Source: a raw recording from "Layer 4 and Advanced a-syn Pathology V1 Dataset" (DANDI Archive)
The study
Alpha-synuclein preformed fibrils, which seed Lewy-like aggregates, were injected into mouse primary visual cortex (V1). Neuronal calcium was then imaged in vivo to follow layer 4 activity 3-6 months after injection and, in a different mouse line, activity at an advanced stage of pathology.

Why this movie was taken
It is one of many runs in that collection, not chosen for what it shows. A live Scnn1a-Cre:GCaMP8s mouse was imaged by two-photon in V1, 3 months after injection; the file does not say whether it got fibrils or was a control. The run is labelled DG, read as drifting gratings; stimulus times are not stored. GCaMP8s, mainly in layer 4 excitatory neurons, brightens when they fire; it does not label aggregates. Left: fluorescence. Right: the same field as dF/F against each pixel's 30th percentile in the clip, black 0% to white +53%; fine speckle is noise, embossed edges are tissue motion. The clip covers 59.6 s of a longer run (raw frames 274-873 of 1500, 10 Hz), 150 frames 0.4 s apart, each averaging 4 raw frames, rigidly aligned and smoothed. Brief events are blurred. Scale not recorded; orientation may be rotated or mirrored.

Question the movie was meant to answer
Which cells in this V1 field change in calcium signal during a visual stimulation run, when, and are any changes shared between cells?

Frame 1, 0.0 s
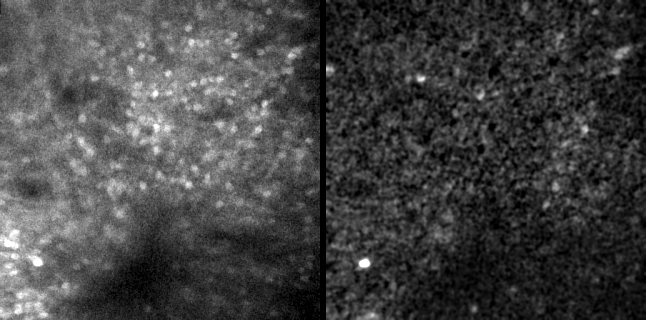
Few neurons in layer 4 of this visual cortex carry raised calcium as the clip opens, against a field already about 9% above its baseline. Scnn1a-Cre restricts GCaMP8s largely to layer 4 excitatory cells, which are known to receive thalamic input from the lateral geniculate nucleus, excite one another locally and pass signals toward layer 2/3. When such a cell fires, voltage-gated channels admit calcium, the sensor binds it and brightens, and pumps and buffers then clear it, so brightness follows recent spiking. Dozens of small labelled somata lie in a diffuse glow, probably out-of-focus dendrites and axons, and the dark patches among them are probably blood vessels or their shadows.

In dF/F, one soma in the very bright cluster at the field's edge stands out near the top of the scale, while a few scattered cells are modestly raised. Many cells that are bright in raw fluorescence show little dF/F, so their brightness probably reflects sensor level or resting calcium rather than current firing. Drifting gratings normally recruit orientation-tuned subsets, so the run can test whether cells rise separately or together. Without stimulus times, the active cells cannot be called visually driven, and nothing here reveals fibril treatment.

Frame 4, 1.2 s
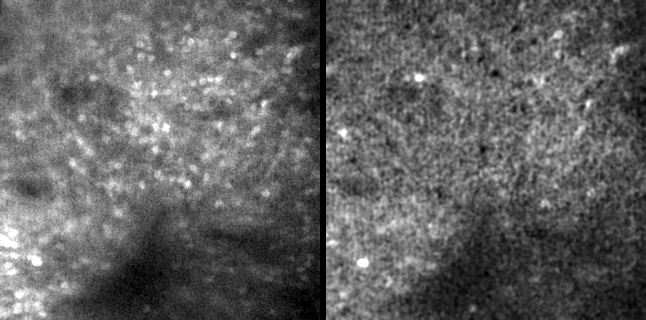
Layer 4 shifts from sparse activity to a field-wide rise in calcium signal. After a brief dip at 0.4 s, the glow between somata brightens first around the very bright cluster at 0.8 s, then across most of the field by 1.2 s, when the mean signal is about 19% above baseline; the shadowed region changes least. A shared rise in the felt of dendrites and axons would fit many neurons receiving input together, from a grating or a change in arousal. In layer 2/3, such diffuse signals both follow moving gratings and fluctuate coherently without a stimulus (PMC5519560). The tissue also slips sideways at 1.2 s, but more somata gain contrast than lose it, so there is no general loss of focus.

Individual cells follow their own courses. The soma in the bright cluster stays high, so it probably kept firing. One beside the upper dark patch peaks at 0.4 s and then weakens relative to its surroundings, as the rising glow partly masks its decay. A cell near the field's edge lights up only at 1.2 s.

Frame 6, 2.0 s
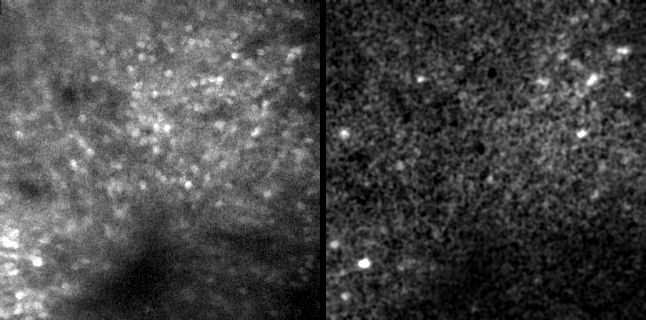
The shared rise ebbs to about half its peak by 2.0 s, as layer 4 brings up a different set of active cells. The glow between somata is still high at 1.6 s, strongest on the side away from the bright cluster, then drops across the field by 2.0 s. GCaMP8s can decay within a few hundred milliseconds, so a brief burst of shared input that stopped could explain the fall. The tissue slips back sideways at 2.0 s as the glow falls, so motion may add a little.

As the glow falls, neurons on that far side stand out: one soma lights up at 1.6 s and stays bright, and at least two others nearer the field's edge become stronger and more compact by 2.0 s. Because they rise against a falling background, local firing is the likelier reading, and their near-overlap, with about half a dozen onsets between 1.6 and 2.0 s, hints at common input. The soma by the upper dark patch keeps fading, probably as calcium clears, the edge cell peaks at 1.6 s, and the cluster soma stays high.

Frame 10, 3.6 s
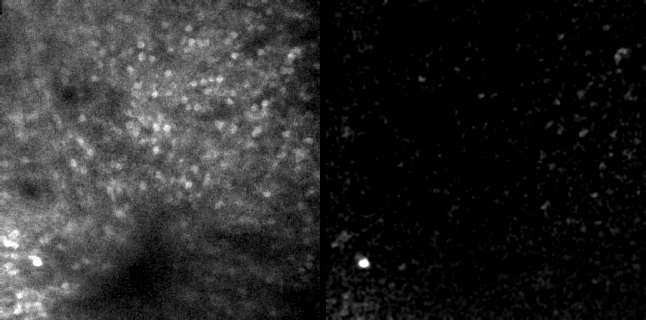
Layer 4 falls nearly silent, leaving one neuron strongly active. The far-side somata that lit up around 2.0 s fade without a visible second rise: one dims sharply by 2.4 s, while another declines gradually until about 3.2 s. The edge cell also fades over this time. This is what brief bursts should look like once spiking stops and pumps and buffers clear calcium, with the slower fade perhaps reflecting a few later spikes.

The glow between somata falls too, in steps, to near or below baseline across most of the field by 3.6 s. Waning common input or arousal fits; the somata keep their shapes and places, so a change of depth is not evident. An arc persists at the far upper edge, either calcium around a nucleus or slight displacement of neighbouring cells.

The cluster soma stays high while its neighbours fade. GCaMP8s should have decayed by now, so this cell is probably still firing, independently of the shared signal.

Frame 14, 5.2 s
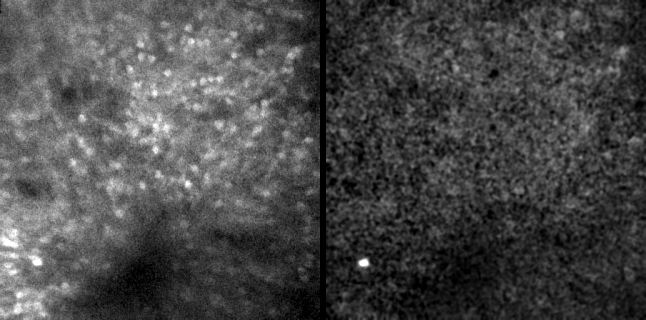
Layer 4 reaches its quietest point at 4.0 s, then enters a second field-wide calcium rise. The glow between somata steps up at 4.4 s, more on the side away from the bright cluster, changes modestly by 4.8 s and spreads across most of the field by 5.2 s, again least in the shadowed region. The first rise began around the cluster, so the two do not share a fixed starting point. A common drive arriving through many dendrites and axons, from a grating or arousal, remains plausible. The tissue slips sideways at 4.0 s, yet more somata gain contrast than lose it between 4.0 and 5.2 s, so the rise does not look like a loss of focus.

Few somata clearly lead this rise. One in the upper field stands out at 4.4 and 4.8 s, before the glow nearly hides it, which fits a brief burst of its own. Another soma looks dark as its surroundings brighten; it was as dim relative to them at 0.0 s and in the trough, so it simply does not join. The cluster soma remains high through both trough and rise, strengthening the case for sustained, independent firing.

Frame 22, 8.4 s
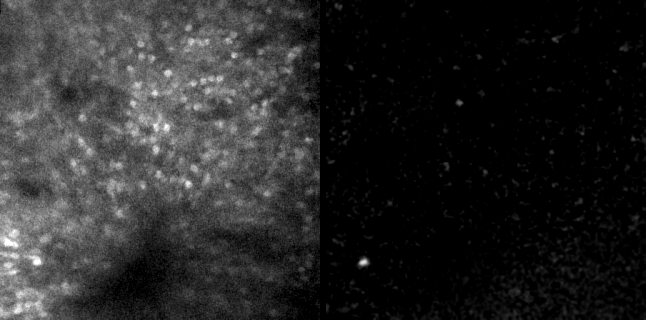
Layer 4 sustains the second calcium rise unevenly for about three seconds, then drops close to or below baseline across nearly the whole field between 8.0 and 8.4 s. The glow between somata peaks around 5.6 s, dips, partly recovers at 6.8 s, dips again, and by 8.0 s is relatively stronger near the bright cluster than at the far edge. Repeated volleys of shared input could produce this. The final fall is so abrupt and widespread that calcium clearance, though fast with GCaMP8s, may be only part of it; a change in collected light could add to it, while tissue position barely changes.

The soma that stayed dark earlier loses its deficit gradually between 6.8 and 8.0 s, independently of the glow, which fits a rise in its own calcium, though slow local drift is possible. Another upper-field soma lights up at 6.8 s, weakens, then peaks at 7.6 s and outlasts the collapse, consistent with its own firing; a soma near the far upper edge joins it at 7.6 s. A far-edge cell peaks around 6.8 s and fades. The cluster soma stays raised throughout, weakening toward the end, so its activity still outlasts the shared signal.

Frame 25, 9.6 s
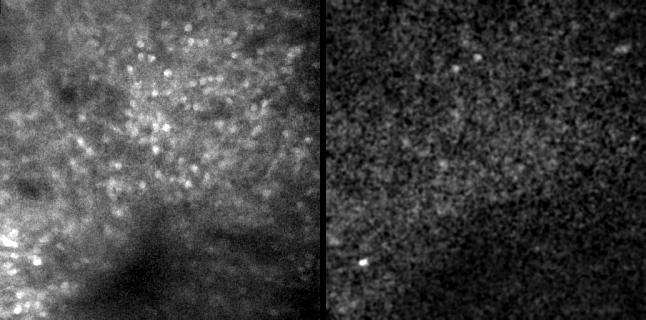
Layer 4 recovers from the collapse into a third, gentler shared calcium rise. The glow between somata returns faintly in the upper field at 8.8 s, strengthens at 9.2 s on the side away from the bright cluster, and reaches the tissue around the cluster by 9.6 s, again least in the shadowed region. Renewed common input or arousal could build this over about a second. The somata keep their places, and more of them gain contrast than lose it as the glow returns, so a neural contribution is more likely than a loss of focus.

Two neighbouring upper-field somata rise above this background, one clear by 9.2 s and the other by 9.6 s. Their staggered brightening probably reflects firing, perhaps from partly shared input. A small far-edge group also strengthens by 9.6 s. The soma that outlasted the collapse is lost in the background by 9.2 s, as expected once spiking stops. The cluster soma stays raised but weaker than at the start, still independent of the shared signal.

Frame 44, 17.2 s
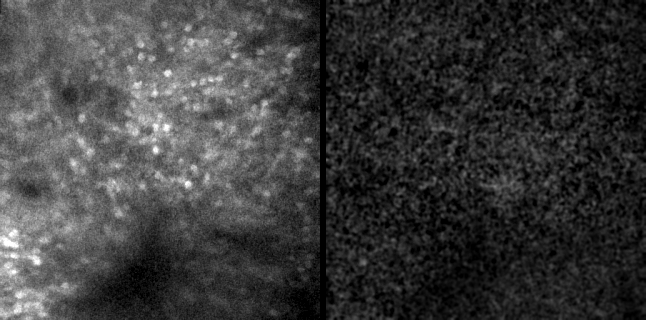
Layer 4 passes through the third shared rise, a scattered burst of single-cell activity and a field-wide trough. The glow between somata strengthens on the far side by 10.8 s, where two somata near the far upper edge light up together, one very strongly; it falls by 12.0 s and returns by 13.2 s. By 13.6 s, at least half a dozen separated somata stand out over modest glow. Such coincident activity could reflect a recruited ensemble, perhaps sharing tuning or input. One of the upper-field pair brightens again among them while its partner does not, so they share only some activity.

At 14.0 s nearly all the tissue drops to or below baseline and stays low until 14.8 s, with several of these somata still faintly raised at first, so their own calcium outlasts the shared signal. The cluster soma declines gradually: raised until about 12.0 s, weaker by 13.6 s and near baseline by 16.0 s, probably as its prolonged firing wanes. At 17.2 s diffuse signal returns, most clearly near the shadowed region's border, without a clearly active soma.

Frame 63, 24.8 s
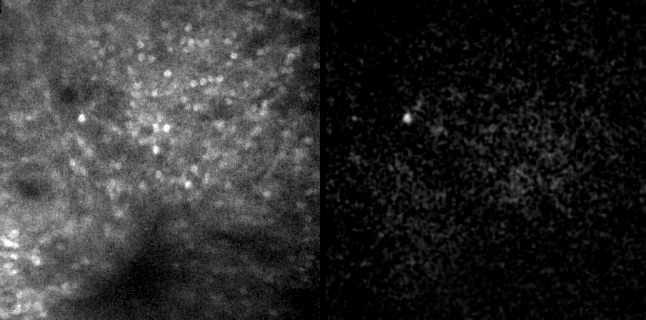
Layer 4 produces a coordinated burst of single-cell activity, which narrows to one persistently active neuron. At 18.0 s a soma by the upper dark patch, not the one active there when the clip opened, rises together with a close neighbour and a far upper-edge soma. By 18.4–19.2 s the two far upper-edge somata that fired together at 10.8 s are raised as well. Shared input could explain these coincidences, but the courses then separate. The neighbour is weaker by 19.6 s and faint by 20.8 s, and the upper-edge somata fade too, as expected when spiking stops and calcium clears. The dark-patch soma stays near the top of the scale until about 20.8 s and is still raised at 24.8 s, too long for one brief burst, so it probably kept firing at a lower rate.

The glow between somata falls on the far side at 19.6 s, partly recovers, collapses at 22.0 and 23.6 s and begins to return by 24.8 s. The surviving soma's rise above its surroundings hardly changes across these swings, so its activity is its own. The cluster soma stays near baseline, so sustained firing is now seen in a different cell.

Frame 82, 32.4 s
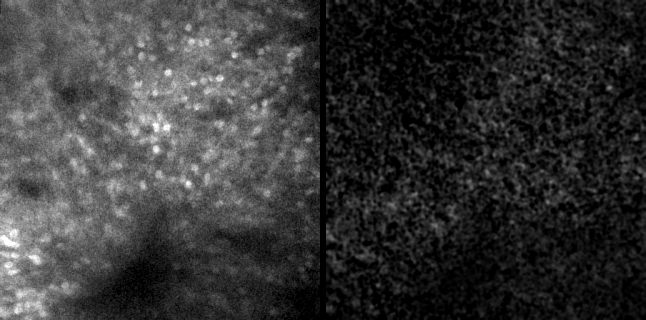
Layer 4 hands activity from one persistent neuron to a new, staggered set, then falls nearly silent. By 26.0 s the dark-patch soma loses its signal as the glow around it rises, so its long firing probably stopped and calcium cleared; lost light alone would not fit. A far-edge soma is now near the top of the scale, with weaker mid-field somata. The glow drops at 26.4 s and returns over the next second, while a soma near the shadowed region's border lights up at 27.2 s. The far-edge soma peaks again at 27.6 s, so it fires at least twice, and an upper-field soma lights up strongly at 28.4 s as the border soma fades. Shared input may have opened this episode, but the cells do not follow one course. The tissue slips repeatedly between 25.6 and 28.8 s, so weaker spots are less certain.

From 30.0 s the glow changes sides: stronger away from the upper field, then mainly on the bright cluster's side at 31.2 s, lost across the field at 31.6 s, and faint and broad at 32.4 s. With few active somata beneath it, this patchiness could reflect local neuropil input, though a small tilt cannot be excluded.

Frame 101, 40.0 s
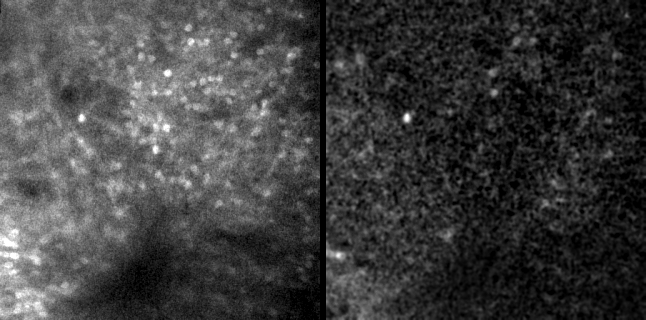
Layer 4 leaves its near-silence in a staggered sequence, ending with one dominant neuron. At 33.6 s only a soma near the shadowed region's border is modestly raised. By 34.8 s the glow returns across much of the field and a tight pair near the far upper edge lights up; at 35.2–35.6 s the dark-patch soma that fired from 18.0 s, a mid-field soma and a second far upper-edge soma follow. The two upper-edge sites thus rise together for the third time, which suggests shared tuning or input. At 36.0 s the dark-patch soma saturates the scale with thin processes leading from it, probably dendrites filled with calcium by backpropagating spikes or synaptic input. They fade by 37.6 s while the soma stays high, perhaps because thin processes clear calcium faster.

The mid-field soma peaks at about 38.0 s, after the upper pair has weakened, so any shared input did not impose one time course. The dark-patch soma outlasts the field-wide collapse at 38.8–39.2 s, which favours its own repeated firing. By 40.0 s it has weakened, and a spot at the field's edge in the bright cluster, not the cluster soma that was active earlier, brightens briefly with glow around it.

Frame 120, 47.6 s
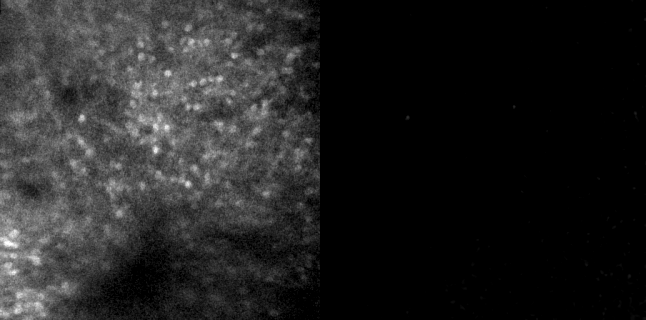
Layer 4 falls quiet, produces one more coordinated burst, then drops into another deep trough. By 42.4 s the dark-patch soma has faded to a low level without quite reaching baseline, and the spot in the bright cluster is already gone by 40.8 s. The dark-patch soma brightens again by 44.0 s, with a weaker soma nearer the field's edge, and peaks at 44.4 s while the field around it is below baseline. At 45.2 s it is still high, though already declining, alongside several scattered somata and glow across most of the field. It therefore leads the shared rise rather than following it, which fits a strongly responsive cell firing before the wider drive arrives, or firing on its own.

The glow collapses at 46.0 s and returns briefly at 46.4 s, mainly in mid-field and on the far side, while the dark-patch soma weakens. At 47.6 s virtually all tissue is below baseline and raw fluorescence is at its lowest so far, though relative to a slow fading of the whole field the trough at 4.0 s was deeper. The same somata remain visible in place. Calcium clearance probably contributes, but lost light could too, so this cannot be read as complete neuronal silence.

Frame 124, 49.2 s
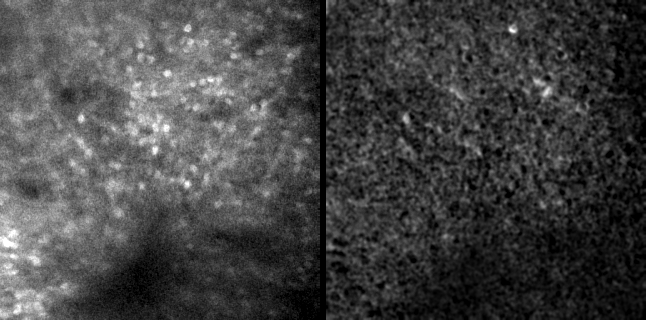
Layer 4 climbs out of the deep trough into another shared calcium rise, with few clearly active cells. The glow between somata returns faintly at 48.0 s on the side away from the bright cluster, stays weak at 48.4 s, then spreads across the field by 48.8 s and strengthens by 49.2 s, least in the shadowed region. Locomotion, which raised excitatory activity in layers 2/3 and 4 during visual stimulation in other mice (PMC5030095), could explain this, but running was not recorded here. The tissue shifts sideways at 49.2 s, with embossed edges around the cluster and dark rings at upper-field somata; the glow had already spread at 48.8 s, before that shift, so motion alone does not account for it.

The dark-patch soma stays slightly above baseline through the trough and brightens modestly with the field, so residual calcium or low-rate firing is likely. The far upper-edge soma that joined the 18.0 s burst lights up abruptly at 49.2 s and is also brighter in raw fluorescence, which favours its own firing. Two adjacent upper-field spots and a thin streak appear then too, but their elongated shapes could reflect displacement rather than spiking.

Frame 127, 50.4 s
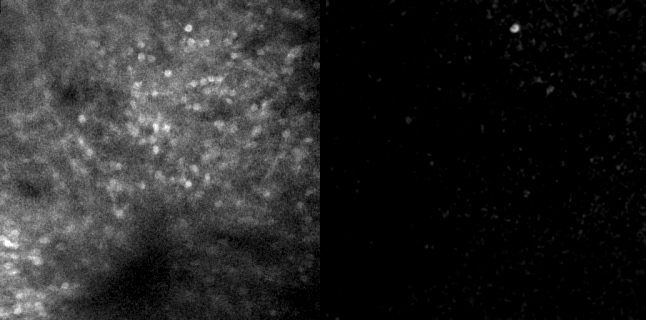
Layer 4 loses its shared calcium rise within about a second, leaving one strongly active neuron. The glow between somata holds at 49.6 s, mainly in the mid and upper field, drops sharply by 50.0 s and lies below baseline almost everywhere by 50.4 s. Ending common input followed by calcium clearance could explain this. The tissue slips back at 50.0 s, and most somata lose some contrast along with the glow rather than sharpening, so a return into focus is not the cause; lost light could still contribute.

The far upper-edge soma stays near the top of the scale through 50.0 s as the glow falls, favouring its own repeated firing; it weakens and looks more ring-like at 50.4 s, perhaps from sensor excluded from its nucleus. The adjacent upper-field spots, which I suspected were displacement, sharpen into two compact somata as the glow falls. The stronger of them also fired briefly at 38.0 s, so firing is now likelier; both are faint by 50.4 s. The thin streak is gone by 49.6 s, as displacement would predict. The dark-patch soma also fades to near baseline.

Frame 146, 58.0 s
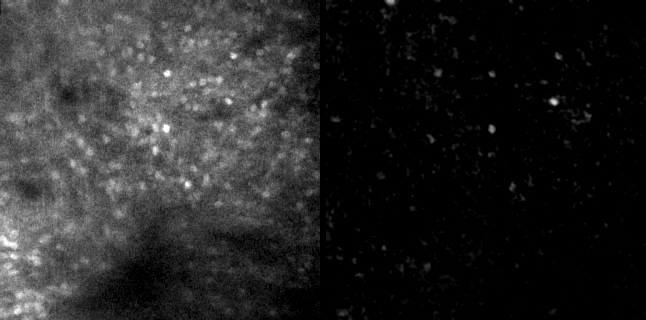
Layer 4 passes through a near-silent spell, then a staggered set of neurons fires across another shared calcium rise. The far upper-edge soma is faint by 51.6 s and nearly lost by 52.8 s, so its firing has probably stopped. By 54.4 s a soma between the upper dark patch and mid-field is near the top of the scale, with weaker somata toward the shadowed region and in the upper field, while glow is largely confined to the bright cluster's side.

That leading soma stays high at 55.6 s as the glow broadens, then weakens by 56.8 s, so its course does not follow the shared signal. At 56.0 s about five separated somata rise within one frame, the tightest coincidence of the clip so far, which points to common input; slight tissue motion at 56.4–56.8 s follows this onset rather than preceding it. One upper-field soma among them peaks at 56.4 s, sinks with the glow at 57.2 s, then lights up again at 58.0 s over a dark field, joined by a mid-field soma and several weaker ones. This second rise against a low background favours firing. The collapse at 57.2 s leaves the somata in place, so it probably mixes calcium clearance with some loss of light.

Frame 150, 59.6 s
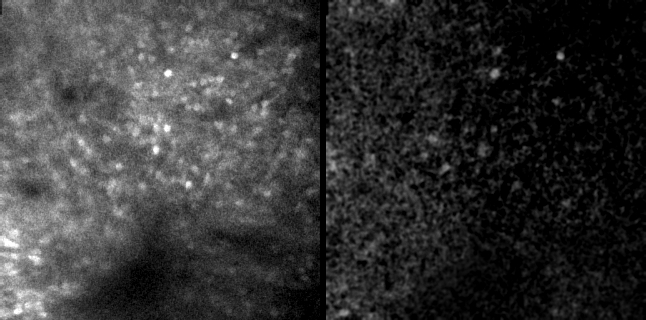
Layer 4 sinks to a brief trough, then begins another uneven calcium rise as the clip ends. The upper-field soma that fired again at 58.0 s dims sharply by 58.4 s and is faint by 59.6 s, and the mid-field soma fades too, as expected when spiking stops and calcium clears. The glow between somata returns faintly at 58.8 s and strengthens over the half of the field that includes the bright cluster, while the far side stays mostly near or below baseline. Embossed edges around the cluster at 58.8 s show tissue motion as the glow returns, but by 59.6 s the tissue is back near its 58.4 s position while the one-sided glow persists. Regional neuropil input is therefore plausible, though a tilt cannot be excluded.

Two separated upper-field somata stand out by 59.6 s against this dark background, favouring their own firing. One was already modestly raised at 58.0 s; the other strengthens mainly at the end, and is the soma that stayed dark during the second shared rise. A few weaker mid-field cells join, perhaps through partly shared input, but the clip ends before their courses can be compared.

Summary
Layer 4 excitatory neurons are known to combine thalamic and local input; when they fire, calcium enters and GCaMP8s brightens, then fades as calcium is cleared. Here, a few neurons at a time fired strongly over a fluctuating shared signal. A soma in the bright cluster was high when the clip opened and declined gradually, through shared rises near 1.2, 5.2 and 9.6 s, to near baseline by 16.0 s. At least six separated somata were active at 13.6 s. A soma by the upper dark patch was active from 18.0 to 25.2 s, from 35.2 to about 41 s and again near 44.4 s. Other somata peaked at 26.0 and 27.6, 28.4, 49.6 and 54.4 s, about five rose together at 56.0 s, and two stood out at 59.6 s. Activity therefore passed between cells, some brief and some persistent. The shared signal repeatedly collapsed, lowest in raw signal at 47.6 s, though relative to a slow fading of the field the 4.0 s trough was deeper. The same somata stayed in place throughout, so depth shifts are not needed to explain these collapses, but lost light could add to calcium clearance.

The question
The movie answers this partly. It shows which cells change and when: the cluster soma (from 0.0 s, near baseline by 24.8 s), the dark-patch soma (three episodes, with a trace at 47.6 s), and two upper-field somata (59.6 s), among others. Some changes are shared. With the surrounding glow subtracted, onsets in 34 active cells cluster in time more than independently shifted traces would, also when moments of tissue motion are left out; groups start near 2.0, 18.0, 35.2 and 56.0 s. The cells then follow different courses, so they share only part of their activity. Diffuse rises, as at 5.2 s, span much of the field, but their neural share is uncertain. Two other grating-labelled runs from this collection, in different mice, show a clear 4.0 s rhythm in both cells and glow; in this clip no such rhythm stands out. Without stimulus times, no response can be assigned to gratings, and treatment remains unknown.

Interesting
1. The cluster soma stayed raised for about 12 s while slowly declining, independently of the shared signal. This could be sustained firing, or slow calcium handling in a stressed or strongly expressing cell. I am confident of the persistence, not its cause. Cell-attached recording during imaging, and tracking the cell across runs, would separate these.

2. The dark-patch soma was active in three episodes, and thin processes lit up with it at 36.0 s. Two sites near the far upper edge also rose together three times, near 10.8, 19 and 35.6 s. Strong or shared tuning, or unusual excitability, could explain this. Recurrence is fairly sure; dendritic identity is probable and common input a guess. Aligning episodes with grating orientation, and faster imaging with a structural label, would test these.

3. Diffuse signal rose and fell field-wide, sometimes on one side first, without a general change in focus. Similar swings occur in a spontaneous-activity run from another mouse, so they do not need gratings; in layer 2/3, neuropil both follows gratings and fluctuates coherently without them (PMC5519560). The pattern is clear, the cause uncertain. Recording running, pupil size and laser power, with a calcium-insensitive red reference, would separate neural drive from light or motion.

